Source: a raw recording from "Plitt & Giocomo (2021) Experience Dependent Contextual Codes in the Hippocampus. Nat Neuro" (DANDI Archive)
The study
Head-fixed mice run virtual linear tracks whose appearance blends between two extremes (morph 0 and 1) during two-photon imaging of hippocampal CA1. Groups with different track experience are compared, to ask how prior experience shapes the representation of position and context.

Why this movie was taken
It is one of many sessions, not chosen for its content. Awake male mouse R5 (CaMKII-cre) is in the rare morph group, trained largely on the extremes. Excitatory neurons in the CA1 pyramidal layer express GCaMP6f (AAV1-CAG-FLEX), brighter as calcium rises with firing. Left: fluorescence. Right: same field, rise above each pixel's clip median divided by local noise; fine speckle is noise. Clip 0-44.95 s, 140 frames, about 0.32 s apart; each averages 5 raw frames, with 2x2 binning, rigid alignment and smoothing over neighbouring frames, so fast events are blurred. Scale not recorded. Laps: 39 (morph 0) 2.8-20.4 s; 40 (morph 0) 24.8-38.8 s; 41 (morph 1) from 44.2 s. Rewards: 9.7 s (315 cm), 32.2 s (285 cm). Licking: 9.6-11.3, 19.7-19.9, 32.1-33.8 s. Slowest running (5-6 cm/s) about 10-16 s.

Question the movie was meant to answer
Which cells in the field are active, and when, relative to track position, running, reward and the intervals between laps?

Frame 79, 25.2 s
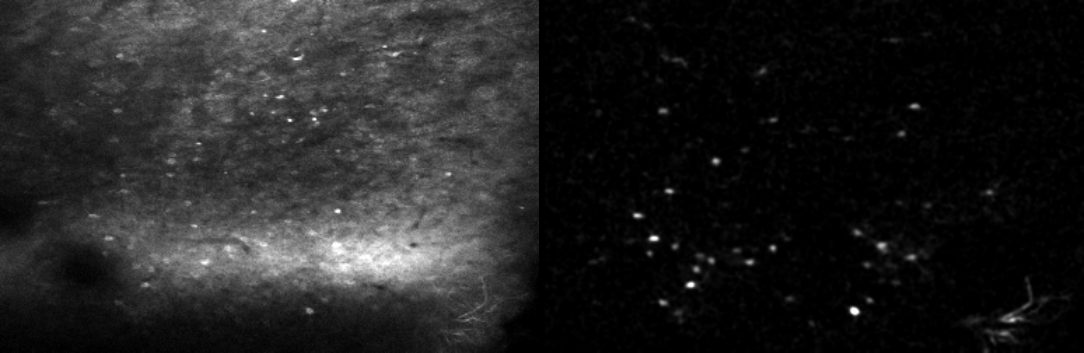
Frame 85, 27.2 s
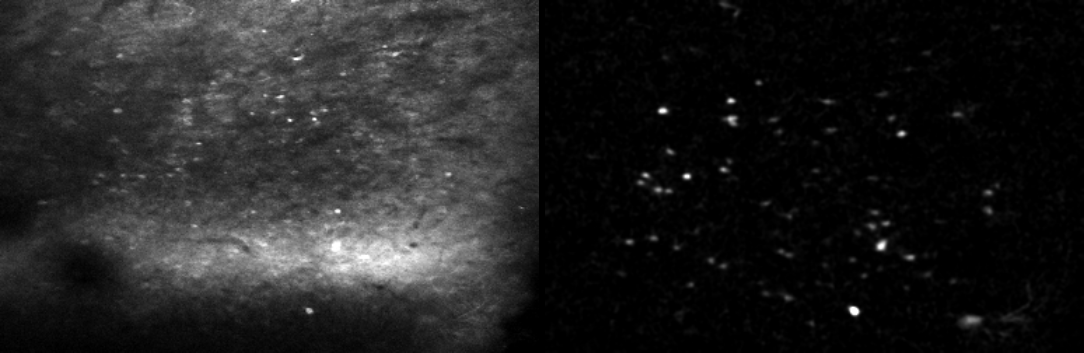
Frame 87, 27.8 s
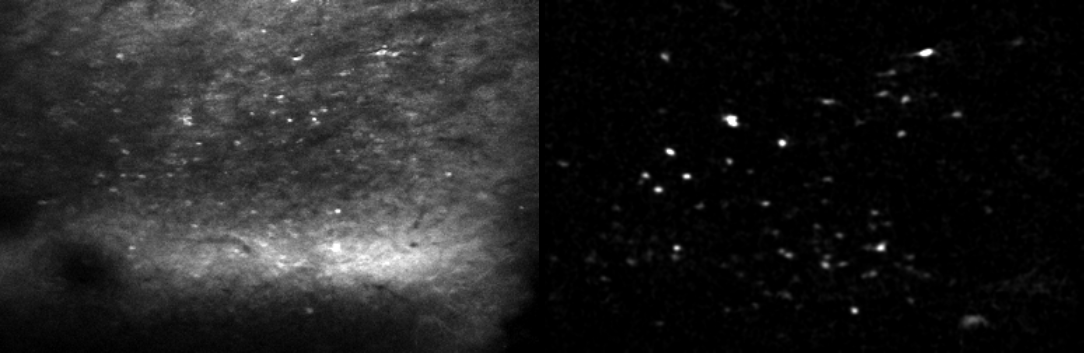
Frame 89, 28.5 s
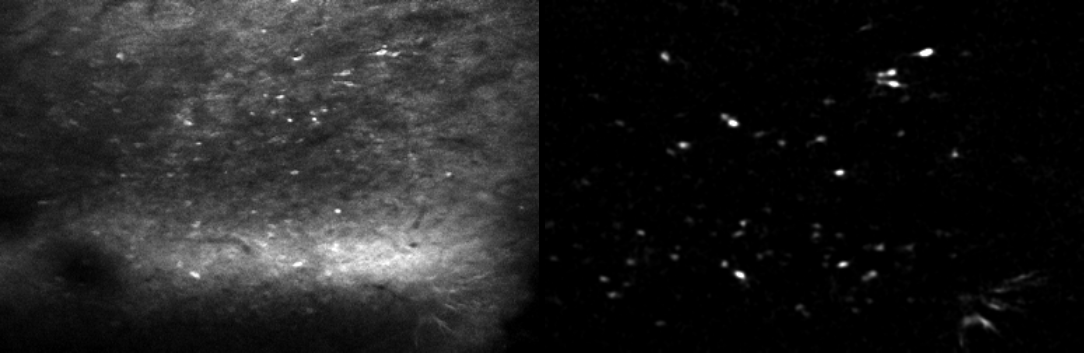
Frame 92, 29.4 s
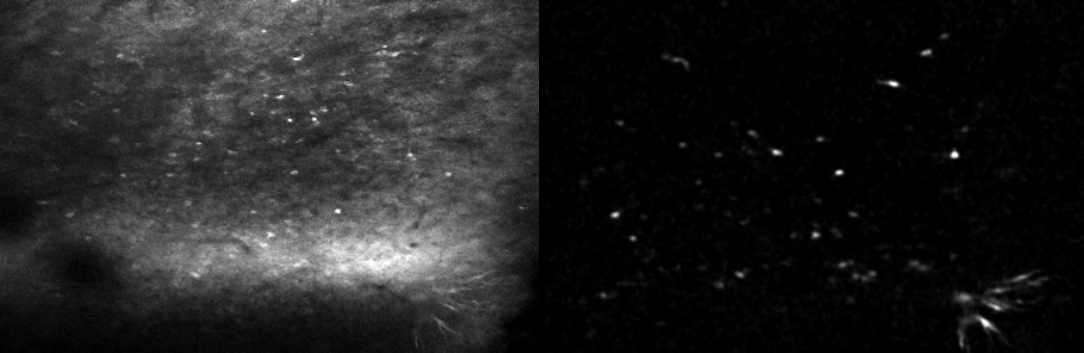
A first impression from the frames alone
The second arbor's arched process lies on or very near the lingering base of the first arbor. Frames show: after the first arbor's branches fade, a diffuse body remains at its base (27.2-27.8 s). At 28.1 s an arched process brightens at almost the same place, before the upper fan and its separate rounded body peak near 29.4 s. The notes compared only the fan's body with the first base and concluded that two neurons were likely. Inference: the second event may combine two sources, with the first neuron re-firing or lighting a different branch set (arch) and a neighbour lighting the fan. It could instead be one neuron with branch-dependent timing. Established: dendritic branches of one CA1 neuron can differ in calcium entry.

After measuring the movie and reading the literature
Two neighbouring neurons overlap; first does not refire
In one event, an arched process that seemed to light up on the fading body of a hippocampal neuron rose and fell together with a neighbouring neuron's branches, and probably belongs to that neighbour, while the first body showed no clear sign of firing again.

What could not be tested comes first: there are no unsmoothed frames, no z-stack, and only one event in which arch and fan light together. The conclusion is for one pair of neurons in one clip.

The first reader saw a soft body left at the base of a fading dendritic arbor, then an arched process brightening at almost the same place, and suggested that the first neuron fired again into other branches while a neighbour lit the fan.

The scene is real. Neuron 1's branches peak at frame 80, its body at 83-85; neuron 2's branches peak at 91-92, its body at 93-94. Bodies lagging branches is published for other pyramidal cells.

The reader's refutation condition was that arch and base are distinct, or that arch and fan rise and fall together. All four measured parts, two of arch and two of fan, share half-rise within 0.7 frame and half-decay within 0.5 frame. None of 78 other bright spots in the field matches that timing, though most are cell bodies. Arch and fan fall on the same components in four of four factorisations. The arch's bright limb is about 13 display pixels from the old base, but its apex and left limb overlap the rim. The arch looked early because its apex still carried the first body's light. A true lead under about 0.3 s would be hidden by averaging.

Did neuron 1 fire again? Its core and lower-left patches show no event-2 signal (+27 of 3249, -68 of 1459); injected re-firing of about 10-25% or more would have shown. Against this, the left-edge and whole-body patches, and three branch patches, do carry event-2 signal. When split, the branch rises sit where fan or arch cross, and only 24 of 456 bright neuron-1 branch pixels re-light. I read these as overlap, not re-firing.

A weak stalk joins neuron 2's body to the arch apex: 676 units, against -41 (sd 222) in dark strips, reached by 1.4% of them. It is 465 units at frame 91 but 11 at frame 96 for similar body brightness, so it is not body blur alone. It does peak a frame or two after the arch. I infer that the arch is a branch of neuron 2 (about 78%); a third cell in step is the main rival (13%).

The record is silent on dendrites and the paper could not be opened. The nearest paper opened, PMC13475495, already describes events shared across branches with slow bodies; neighbour overlap is a known problem. Nothing of substance is left as new.

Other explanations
(a) Neuron 1 re-fires into the arch while a neighbour lights the fan (the first reader's inference). For: apex and left limb overlap body 1's rim; 2 of 4 body patches and 3 neuron-1 branch patches carry event-2 signal. Against: those signals sit where arch or fan cross, the clean core and lower-left patches show none, only 24 of 456 neuron-1 branch pixels re-light, and arch and fan share a time course. About 0.06.

(b) The arch belongs to a third neuron, body out of plane, active in step with neuron 2. For: weak stalk; many processes cross this corner at other times. Against: 0 of 78 other spots match that timing. About 0.13.

(c) One neuron with branch-dependent timing. Against: two bodies about 23 display pixels apart with separate time courses. About 0.02.

(d) Motion, focus, display or processing artefact making the structures. Against: visible in the fluorescence panel as well as the difference panel, recorded shifts at most 1.6 px. About 0.01.

Why the bodies lag is untested here; slower somatic calcium and indicator kinetics are the published account.

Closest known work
Nearest: PMC13475495 (opened, passages): CA3 pyramidal cells in mice navigating virtually; events usually shared across several or all dendritic regions and soma, somatic rise and decay slower. Same: branches together, body late. Differs: CA3, identified single cells.
PMC6974354 (opened, passages): V1 layer 5; sibling branches correlated 0.92 (GCaMP6f), soma slower than dendrites (GCaMP6s). Same kinetics, other cell type.
PMC9795003 (opened, passages): cultured hippocampal neurons; calcium rises first in dendrites, last in nucleus. In vitro dye.
PMC8815790 (opened, passages): false transients from neighbouring cells and dendrites, unmixed by factorisation. Same overlap problem.
PMC9249394 (opened, passages): transverse imaging of CA1 with apical dendrites; no matching result in the passages read.
PMC8979587 (abstract only): branch-specific failure of calcium influx in L2/3 cells, the kind of effect proposed; not needed here.
PMC12483510 (search listing only).
Left as new: nothing of substance; only this one pair of overlapping cells.

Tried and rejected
My first draft cited only the one neuron-1 branch patch that stayed dark (-154 to -14 units at frames 88-94) and passed over three that rose; all are now reported and were split spatially. Likewise, I had fitted only the lower-left body patch; the left-edge and whole-body patches, which do carry event-2 signal, are now included. My draft also suggested the stalk might be partly blur from body 2; the frame 91 versus 96 comparison argues against blur alone.

Not testable: raw unsmoothed frames, z-stack, session average, a second joint arch-fan event. The half-time routine gives meaningless values for patches silent in an event; not used. A first threshold sum returned NaN (wrong crop) and was redone. The 3-component factorisation merges body 1 with its arbor; the 6-component one splits event 2 into early and late parts in similar ratio for arch and fan.

Processing: five-frame averaging and 1-2-1 smoothing could hide a true lead of arch over fan shorter than about 0.3 s and could make onsets look more alike; 45 s of a longer session gives only one event. Subtracting each pixel's median cannot create the arch, which is also visible in the fluorescence panel. Two-dimensional imaging (one plane) could itself produce the apparent contact between arch and body 1.

